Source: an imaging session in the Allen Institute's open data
# A lone patch, a crowded screen and two streams that meet: motion in four visual areas of one mouse

A small patch of moving dots on a dark screen drove about 65 of the neurons imaged in this mouse's visual cortex. When the rest of the screen filled with dots, the typical one lost two thirds of its activity, and the 34 that clearly favoured the patch lost about nine tenths. It made no measurable difference whether the new dots moved with the patch or straight against it.

Three neurons in primary visual cortex behaved the other way round. They ignored the lone patch, and two of them ignored every uniform field as well. They fired when patch and background ran into each other along one side of their shared border. So this cortex did register conflicting motion, apparently as a local event at an edge. There was no sign that the patch as a whole stood out, though few of the cells looked squarely at it.

## The system and the experiment

Primary visual cortex (V1) holds a map of the visual field. Each neuron answers to a small region, its receptive field, and is restrained by what happens around that region. V1 feeds a ring of higher areas. Three of them, the anterolateral (AL), rostrolateral (RL) and anteromedial (AM) areas, are usually grouped as a pathway for motion and action (Sit and Goard, 2020).

The mouse was a male of nearly six months whose excitatory neurons made the calcium indicator GCaMP6f. It had no task and ran on a disc whenever it chose. All four areas were imaged together, 9.5 times a second, at about 120 and 225 µm deep, in layer 2/3. They yielded 430 cells: 132 in V1, 80 in AM, 98 in AL and 120 in RL. Seven more were set aside as probable copies of a cell in the other plane.

After receptive-field mapping, gratings and two minutes each of blank and black screen, the mouse saw 2,024 one-second dot displays in 51 minutes, separated by half-second gaps. A display was a central patch roughly 20° wide, a uniform field, or a patch within a surround moving in another direction. The last two are called wide fields here. Usually either 60% or all of the dots moved together. Wide fields narrowed the pupil by 23%, so they evidently brought light as well as motion.

V1's response began 50 to 75 ms after the dots appeared. Wide fields excited 187 cells, called dot-driven below. "Activity" means firing inferred from calcium, and "fluorescence" is the calcium signal itself.

## 1. Any surround silences the cells that favour the lone patch

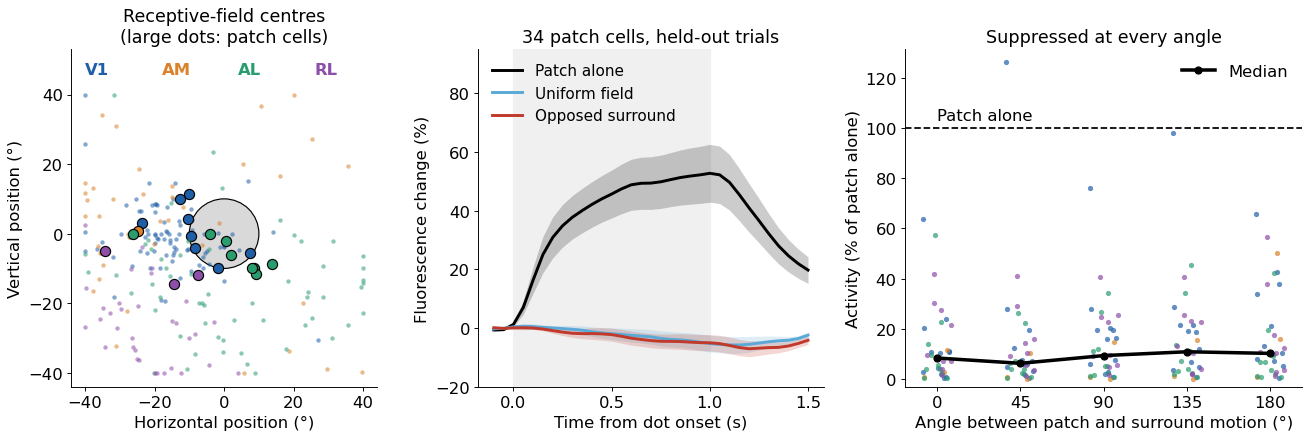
The imaged areas viewed different parts of the screen (left panel; the grey disc is the approximate patch). The V1 cells typically looked 16° left of centre, near the patch's left edge. AL looked just below the patch, AM farther left, and RL far to the lower left. Fewer than 20 mapped receptive fields were centred inside the patch.

The lone patch clearly excited about 65 cells. Wide fields left the median one a third of that activity, but the range ran from silence to no suppression at all. The 34 "patch cells", 8% of the population, are the suppressed end of this range, picked for preferring the patch to wide fields. Twelve were in V1, ten in AL, nine in RL and three in AM. Their receptive fields, where measurable, lay a median 14° from the patch centre, against 26° for other cells. Most cared little how the dots moved. Only six were tuned to patch direction, and incoherent dots gave 81% of the response to fully coherent ones.

On trials not used to pick the cells, a uniform field left a median 8% of their lone-patch activity. A surround moving exactly opposite to the patch left 10%, which was no reliable improvement. The other angles left 6 to 11%.

The suppression was the same whether the mouse ran or stood. It was complete in the first quarter second, before the pupil had appreciably narrowed. It also belonged to the cells themselves: the neuropil, the mesh of fibres around them, kept most of its response.

In other work, somatostatin interneurons pool activity across a wide stretch of V1 and inhibit nearby excitatory cells (Adesnik and colleagues, 2012). A pool drawing on cells of every preferred direction would give just this indiscriminate suppression. Light probably contributes too, because the surround brightened the whole screen. Six of the 34 cells were more active in steady darkness than during the patch, so those may simply prefer the dark.

## 2. Three V1 cells fire where two streams meet

Opposed motion gave the population no general boost. Dot-driven V1 cells were 1.07 times as active for opposed patch and surround as for a uniform field (95% interval 0.91 to 1.24). The ratios were 0.84 in AM, 0.97 in AL and 0.99 in RL. Most of these cells looked at the surround, but the cells excited by the lone patch gained nothing either (median 1.01). In the superior colliculus, a midbrain visual centre, the most superficial excitatory cells are strongly boosted by an opposed surround, although that was shown with gratings centred on their receptive fields (Barchini and colleagues, 2018).

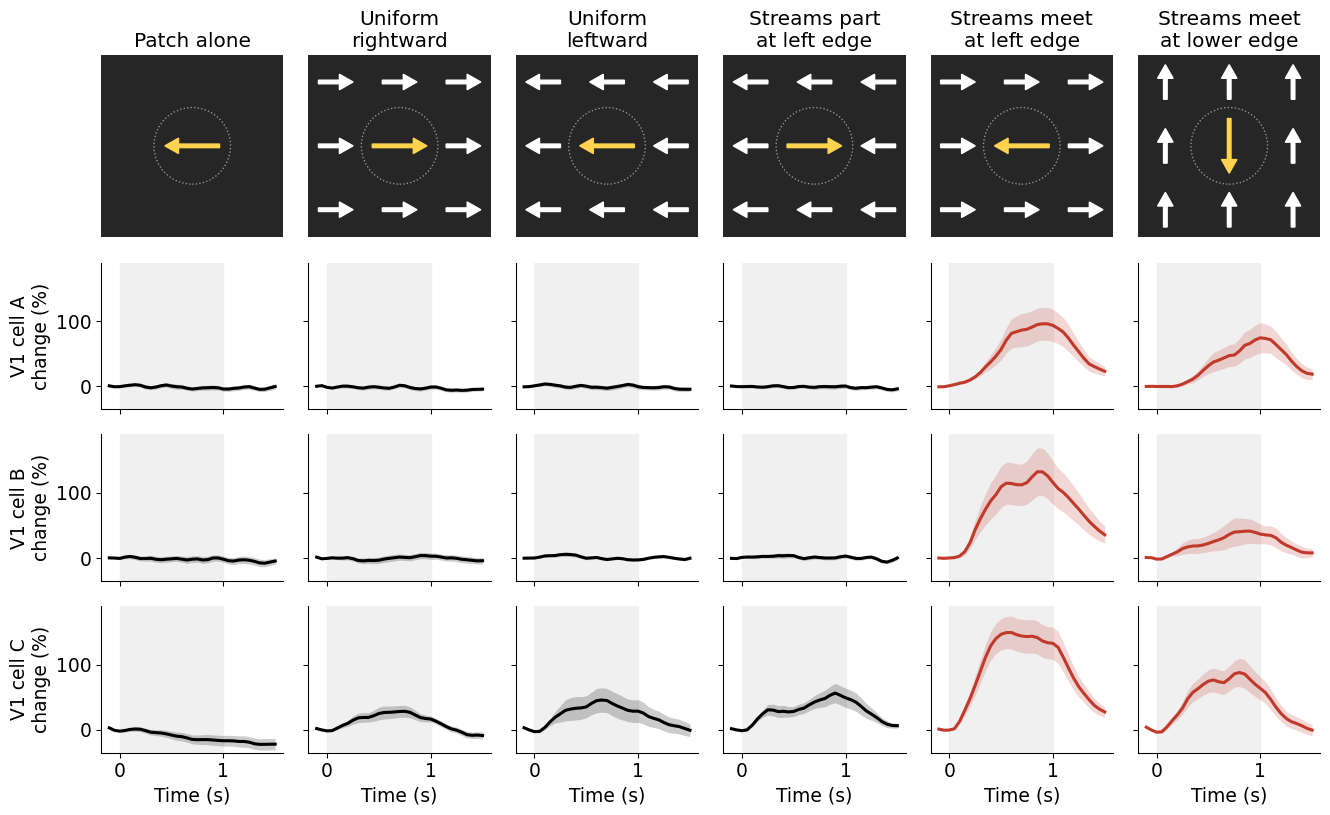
The average hides three cells in the upper V1 plane, shown above with their mean fluorescence and its standard error. All three responded most when the surround moved right and the patch moved left, so that the streams met at the patch's left edge. Cells A, B and C then brightened by 67%, 100% and 126%. Their best responses to any uniform field or lone patch were 3%, 10% and 34%. Cells A and B therefore responded strongly to a combination of two motions that did almost nothing singly.

The arrangement mattered. Reversing both streams keeps the conflict but makes them part at the left edge, and the responses fell to −1%, 2% and 39%. Streams meeting at the lower edge worked (41%, 29% and 65%), while streams meeting at the upper edge did little (0%, 3% and 14%). This fits B and C, whose receptive fields lay at the left edge. It fits A less well, since its field lay just below the middle of the patch. A head-on meeting was not essential, since a rightward surround running into an upward patch also drove them.

Cells A and B responded on only about a third of their best trials, and their responses depended on where the eye pointed (correlations of 0.37 and 0.58). That is expected if a border must fall on a small receptive field. Left-edge meeting raised the V1 neuropil response about a quarter above that to the uniform rightward field, but the other dot-driven V1 cells, taken together, showed no reliable rise.

Three cells make a small sample. The effect held on separate trials for A and C even allowing for a search through 430 cells; B is less secure (p = 0.002 before that allowance). My guess is that each cell has neighbouring input zones that prefer opposing directions, and fires only when both are driven. The cells could instead be responding to dots crowding or vanishing at the border. Either would give a local edge signal without marking an object. That agrees with the report that mice are poor at separating figure from ground by opposed motion alone (Luongo and colleagues, 2023).

## 3. Running lifts V1 as a whole and splits the higher areas

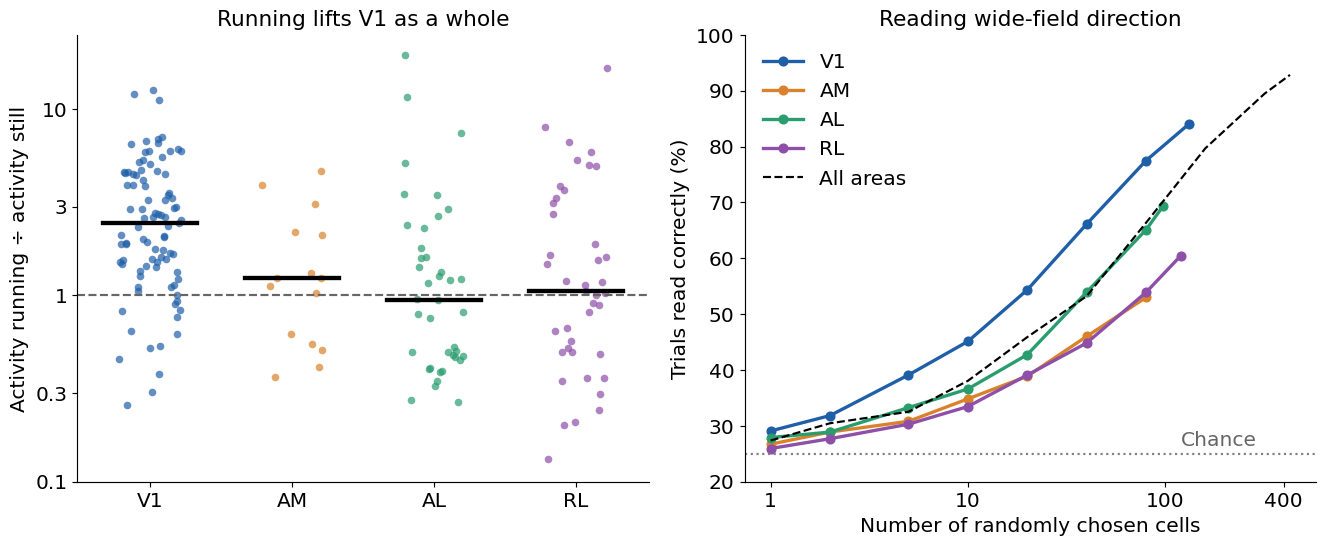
The mouse ran on 37% of dot trials, averaging 31 cm/s, and stood still on 51%. Running multiplied the wide-field activity of the median dot-driven V1 cell by 2.45 (left panel; each dot is a cell). Of 91 such cells, 53 rose reliably and five fell. The gain appeared in every quarter of the dot presentation. It remained when gaze was matched (2.6) and when pupil sizes were similar (2.7).

Dot-driven cells in the higher areas showed little common gain. Their median factors were 1.24 in AM, 0.95 in AL and 1.05 in RL. They were affected, but in both directions: 13 rose and 14 fell in AL, and 15 rose and 12 fell in RL.

The contrast between areas depends on the measure. Judged by the rise in fluorescence at dot onset, the factors were 1.7 in V1, 1.2 in AL and 1.6 in RL. AM gave 1.1 to 1.7, depending on which cells were counted. Only V1's difference from AL holds by every measure.

V1's gain seemed to need something to look at. On the black screen, running took V1 activity to 0.75 of its resting level while raising RL's 1.8-fold, although the mouse rested for only 18 seconds there. Running probably amplifies visual input in V1, whereas some RL cells may receive a movement signal of their own. Other work finds that running acts on V1 through several interneuron types in a stimulus-dependent way (Dipoppa and colleagues, 2018), and that its effect can reverse in anterior higher areas (Christensen and Pillow, 2022).

## 4. V1 carries direction best, and keeps its preferences for the hour

The direction of the wide field mattered to 193 cells: 63% of those in V1, 46% in AM, 44% in AL and 25% in RL. From one trial's activity, all 430 cells identified which of four directions had been shown 93% of the time, where chance is 25%. They reached 98% with fully coherent dots and 88% with 60% coherence.

Forty random V1 cells gave 66%, against 54% in AL, 46% in AM and 45% in RL (right panel above). V1 led partly because more of its cells were dot-driven: 69%, against 19 to 41% elsewhere. Sets of 14 dot-driven cells were closer, at 52% in V1 and 43 to 48% in the higher areas. The single dot size and speed, and weaker signals in some higher-area planes, may also have favoured V1.

The information was concentrated: the five best cells, chosen on other trials, gave 70%, more than 80 random cells did. Running improved the full V1 population from 79% to 90%. Eye, pupil and running changes alone gave at most 38%, and discounting them left the cells at 92%.

The patch's own direction was much harder to recover. V1 identified it among eight on 30% of lone-patch trials and 21% of surrounded ones, where chance is 12.5%. No higher area exceeded 15%. Running was easy to recover: 20 random cells told running from standing on 75% of trials and all cells on 98%, against 58% for always guessing "standing".

Preferences barely moved. Of 143 cells tuned in the first half of the dot presentation, 81% had the same best direction in the second, close to the 86% agreement between alternate trials. A readout learned in the first quarter scored 89% in the second and 86% in the last.

Response strength was less fixed. Between the first and last quarters, 46 of the 187 dot-driven cells changed more than twofold, compared with seven between interleaved sets of trials. The median V1 cell held steady, while those in AL and RL lost nearly a fifth. Stable wiring probably sets each cell's preference, while excitability, gaze or slight focus drift varies its strength.

## 5. The mouse brakes at wide fields throughout the session

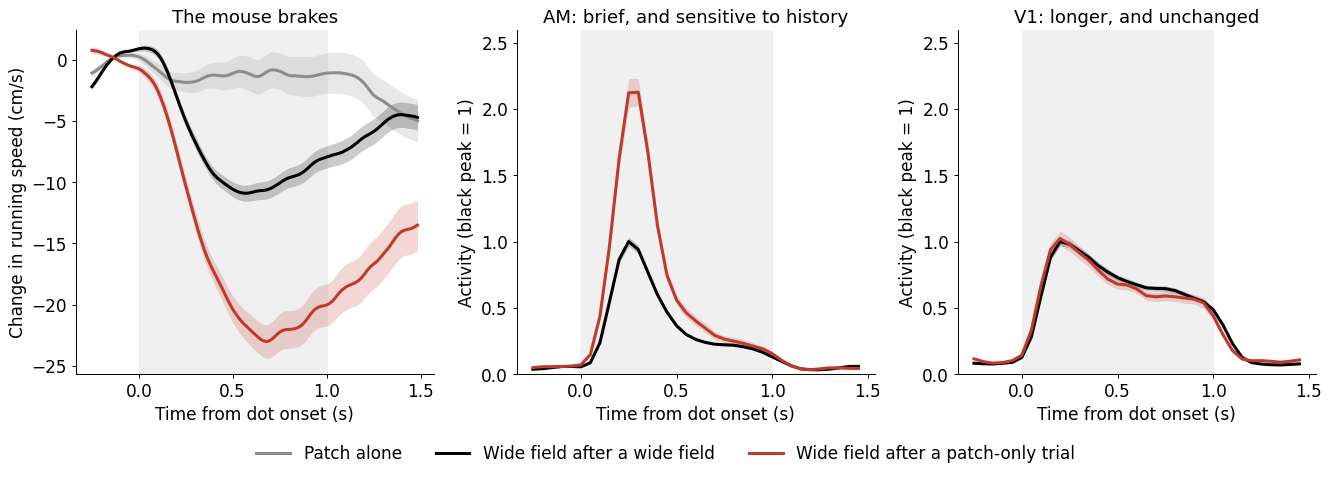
When a wide field appeared during a run, the mouse slowed within 0.2 s. It lost an average of 12.6 cm/s from a starting speed of 41, and slowed on 80% of 483 such trials. The lone patch cost only 1.1 cm/s. Partly and fully coherent fields had the same effect, which points to sudden light or texture as the trigger.

Some 1,600 wide fields did not wear the reaction down. Braking averaged 11.0 cm/s in the first quarter and 13.9 in the last, when runs were also faster. The previous few seconds did matter. After a patch-only trial, which left the screen mostly dark for two seconds, the next wide field took off 21.4 cm/s, against 10.4 after another wide field.

This resembles the light-evoked arrest that V1 is known to promote through its projection to the superior colliculus (Liang and colleagues, 2015). That pathway leaves from deeper layers than those imaged here. One consequence is that even in a session without a task, the stimuli were steering the animal's movement.

## 6. A few AM cells burst at onset, and AM adapts to a repeated direction

Together, AM's 15 dot-driven cells gave a brief burst. Late in the one-second display their summed activity had fallen to 26% of its early level, compared with 69% in V1, 57% in AL and 78% in RL. Three very transient cells supplied half of that burst. The median AM cell kept 51%, against 80% in V1.

Like the braking, the AM burst doubled after a patch-only trial (middle panel above), whether the mouse was running or standing. V1's response was unchanged, AL's rose 6% and RL's fell 31%. The doubling came mostly from the same three cells, which more than tripled. The rest together gained only 11%, and one was halved.

The pupil was 48% wider after a patch-only trial, and allowing for this removed about two thirds of the extra burst, so these cells may be reporting a larger step in retinal light. But light cannot explain a second effect of the previous display. When a wide field repeated the previous one's direction, the AM cells preferring that direction were about a third less active than after a different direction (25 cells, p = 0.001). V1 showed no such loss, and in AL and RL the result depended on the measure.

This adaptation may arise after V1, perhaps at synapses onto AM cells that take seconds to recover, although the V1 cells sampled need not be those that feed AM. The session does not show that AM causes the braking. Larger AM bursts went weakly with harder braking (correlation 0.16), but both followed patch-only trials, and the link vanished among trials that followed a wide field.

## 7. A tenth of the cells fire when the dots vanish

Forty-four cells responded when a wide field disappeared, and were at least twice as active in the gap as during the dots. There were 12 in V1, ten in AM, six in AL and 16 in RL. They marked the transition, since steady darkness gave only 19% of that activity. In 16 of them, activity in the gap depended on the direction that had just ended.

Running multiplied these responses by 2.7. The gain was as large in the higher areas as in V1, unlike the gain for ordinary dot responses. A cell that fires when visual flow ends during a run can look like a detector of violated expectation. Here, however, the flow was never tied to the mouse's movement. A response to dimming, or a rebound from inhibition, amplified by running or by the wider pupil that goes with it, would suffice. Muzzu and Saleem (2021) similarly explained V1 responses to halting gratings by ordinary visual tuning combined with running.

## What this session supports

The firmest results are the direction-blind suppression of patch cells, V1's running gain, the stable direction code and the braking. The meeting-stream finding and AM's doubled burst each rest on three neurons. Everything comes from one mouse, and each area was sampled at one place in its map, so differences between areas may partly be differences in where they looked. The mechanisms are proposals, because no interneurons were recorded and nothing was perturbed.

The meeting-stream cells make the clearest prediction. If they detect converging motion, moving the patch so that its right edge falls on their receptive fields should make them prefer the opposite pairing: patch rightward, surround leftward.

